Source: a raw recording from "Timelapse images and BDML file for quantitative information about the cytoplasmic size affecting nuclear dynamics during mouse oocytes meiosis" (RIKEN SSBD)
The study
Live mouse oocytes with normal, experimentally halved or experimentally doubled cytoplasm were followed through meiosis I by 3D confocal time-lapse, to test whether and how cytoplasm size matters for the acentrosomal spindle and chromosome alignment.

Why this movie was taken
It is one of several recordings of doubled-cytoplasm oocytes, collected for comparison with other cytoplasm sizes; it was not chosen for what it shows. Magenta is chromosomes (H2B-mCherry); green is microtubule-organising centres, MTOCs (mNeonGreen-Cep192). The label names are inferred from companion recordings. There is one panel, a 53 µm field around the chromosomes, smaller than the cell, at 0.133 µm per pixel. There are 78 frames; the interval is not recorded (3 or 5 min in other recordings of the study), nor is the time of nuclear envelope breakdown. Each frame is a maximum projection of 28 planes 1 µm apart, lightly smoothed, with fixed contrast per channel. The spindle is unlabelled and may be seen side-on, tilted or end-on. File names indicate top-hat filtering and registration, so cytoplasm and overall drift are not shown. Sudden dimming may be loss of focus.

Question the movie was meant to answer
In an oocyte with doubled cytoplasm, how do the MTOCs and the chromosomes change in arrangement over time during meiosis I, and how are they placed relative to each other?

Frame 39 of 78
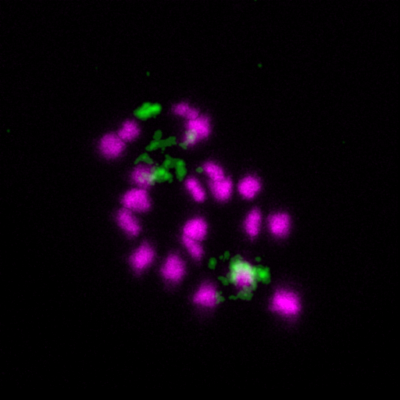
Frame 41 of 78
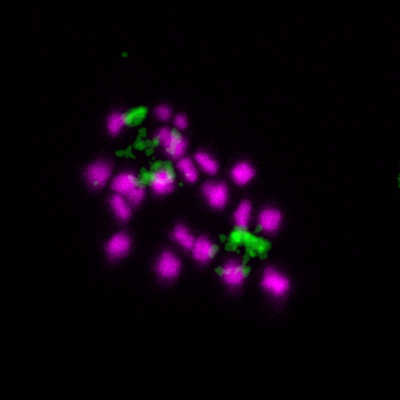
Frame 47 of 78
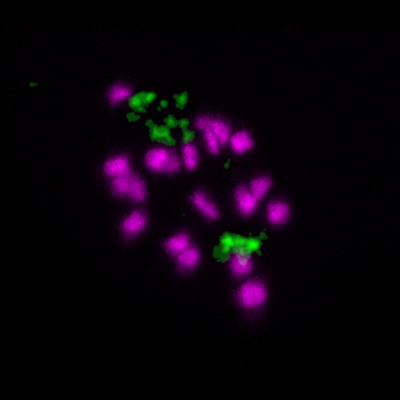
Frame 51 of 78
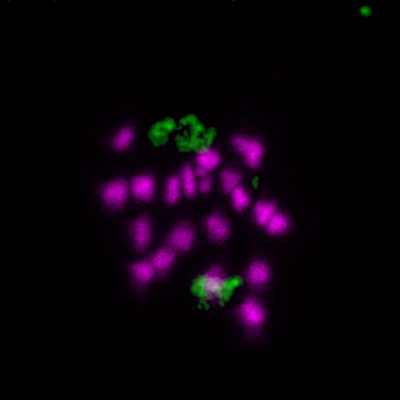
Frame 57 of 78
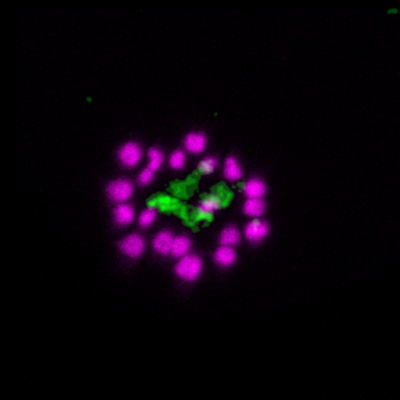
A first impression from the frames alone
One very small bivalent recurs as two separate dots, later aligned with the spindle axis, well before anaphase. A pair of chromatin dots much smaller than the other bodies recurs: beside the ribbon in frames 38-45, within the belt in frames 53, 62 and 64, and again in frame 73. The dots are about 2-2.5 µm apart, often with a dark gap. In frames 53, 62 and 64, with the poles above and below, the pair runs roughly along the axis; in frame 73, after the spindle has turned, it runs along the new axis. Turning with the spindle suggests a real bi-oriented pair, not chance overlap. It could be the smallest bivalent, held by one distal chiasma and strongly stretched, or homologues that have already lost their connection. Identity across the tumbling interval is inferred, and the notes did not follow this body.

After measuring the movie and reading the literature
Smallest chromosome pair looks like two linked dots
In this one mouse egg cell the smallest matched chromosome pair often looks like two dots about 2 µm apart that line up roughly with the spindle, most simply one ordinary joined pair, although the flat images cannot show the link itself.

The tests that would settle this, a visible link, kinetochores, 3D distance and chromosome labelling, could not be run: the deposit offers only maximum projections without a kinetochore label. What follows concerns one body in one cell.

In meiosis I each of the mouse's 20 chromosome pairs forms a bivalent, two homologues joined by crossovers and pulled towards opposite poles. The first reader saw one tiny body recur as two dots and asked whether it was a stretched bivalent or homologues already apart.

The body is there in most frames 29-67, and a similar pair is there at 73. In the six frames where it stood alone its H2B signal was 105-123 units, 2.3-3.1 % of the total and about half a typical body. Two-dot fits are less steady (sums 92-200, lobes sometimes unequal). Counting gave 19 bodies by algorithm and 20 by eye after splitting one object, so the pair is best read as one of the 20, but the count cannot show whether its halves are joined.

The dots behave like partners. In 26 of 45 frames that could be fitted, they lie a median 2.07 µm apart, at most 2.59 µm. Hand-placed seeds favour close pairs. Their line deviates from the MTOC pole axis by a median 16° in frames 29-45 and 4.9° afterwards, within 8° in 9 of 12 frames. Identity through frames 68-72 and 74-76 is not shown, so the striking match at frame 73 rests on inference.

The dark gap is a minority feature: below 0.6 of the dimmer dot in 8 of 26 frames, shallower in 18. Projection, smoothing and tilt change both gap and distance and could produce part of this appearance; overlap alone is unlikely to keep two equal small bodies together for tens of frames. In PMC4507009, opened in part, bivalents count as hyperstretched above 12 µm between kinetochores and separated homologues oscillate independently. Neither is seen here. A small bi-oriented bivalent is the simplest reading, about 80 %. Chromosome 19 and a single distal chiasma are guesses from size.

At frame 77 a lone dot with about 0.6 of the pair's signal lies near the right MTOC; the others clearly part at frame 78. It may be one homologue leaving first. Its partner is hidden and anaphase may have begun. It is absent in 2 of 2 fully sampled movies.

A similarly small body appeared in 1 of 4 other movies, L3, in 3 of 6 clean measurements; saturation spoils two movies. The record does not mention it and the paper was not found. New is only this instance; the explanation is ordinary.

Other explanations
(a) Homologues already separated by frame 38: about 7 %. Against: they stay neighbours and roughly co-axial through the tumbling; in PMC4507009 separated homologues oscillate independently. For: deep gap in a few frames; the link is not visible. (b) Unusually stretched bivalent: about 8 %. Against: about 2 µm apart, other bivalents are visibly longer, and that paper's hyperstretch limit is 12 µm between kinetochores, a different measure from H2B dot centres. (c) Projection overlap or parts of larger bodies: about 5 % for frames 29-67; about 25 % for the identity of the frame-73 pair. (d) Loss of connection only late, in frames 74-77: about 12 %, compatible with the main explanation before that. For: the frame-77 dot has about 0.6 of the pair's signal. Against or open: origin and partner unseen; frame 77 may already be anaphase (axial 1-99 % range 15.1 to 17.1 µm, partly the dot itself).

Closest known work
Nearest, opened in part: PMC4507009 (passages). 3D kinetochore tracking in aged mouse oocytes; hyperstretched bivalents (over 12 µm between kinetochores) with no H2B signal in the middle stay on the spindle axis for up to 233 min, then become independently moving univalents. Same: two H2B masses with a dim middle, on the axis. Differs: about 2 µm apart, no independent movement seen, doubled cytoplasm, age unknown, no kinetochores, gap in a minority of frames. Left as new: only this instance, a very small bivalent seen as two dots in one cell. PMC11423871 (passages): metaphase plate spacing in mouse oocytes; the passages returned do not treat the smallest bivalent. Not opened, search openings only: PMC4755749, human bivalent disintegration; PMC13192740, cohesion strength and lagging in mouse oocytes, the opposite timing; PMC3865424, small maize chromosomes losing sister cohesion.

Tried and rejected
Automatic counting gave 17-19 bodies and split or merged some, so counts near 20 were finished by eye. Hand tracking through frames 68-76 failed in crowding; the left partner after frame 73 was not found. Alignment control: 18 other elongated bodies deviated by a median 18° by a cruder region-shape method; not the same measure, so no claim that this pair is better aligned. Fits at frames 49, 56, 58 mix in neighbours, and at frames 65-67 tilt shortens the pole axis and the separation (1.07 µm at 66), so projected distance is not read as stretch. My first version said 0 of 3 movies lack the early dot at sufficient sampling; only 2 are fully sampled.

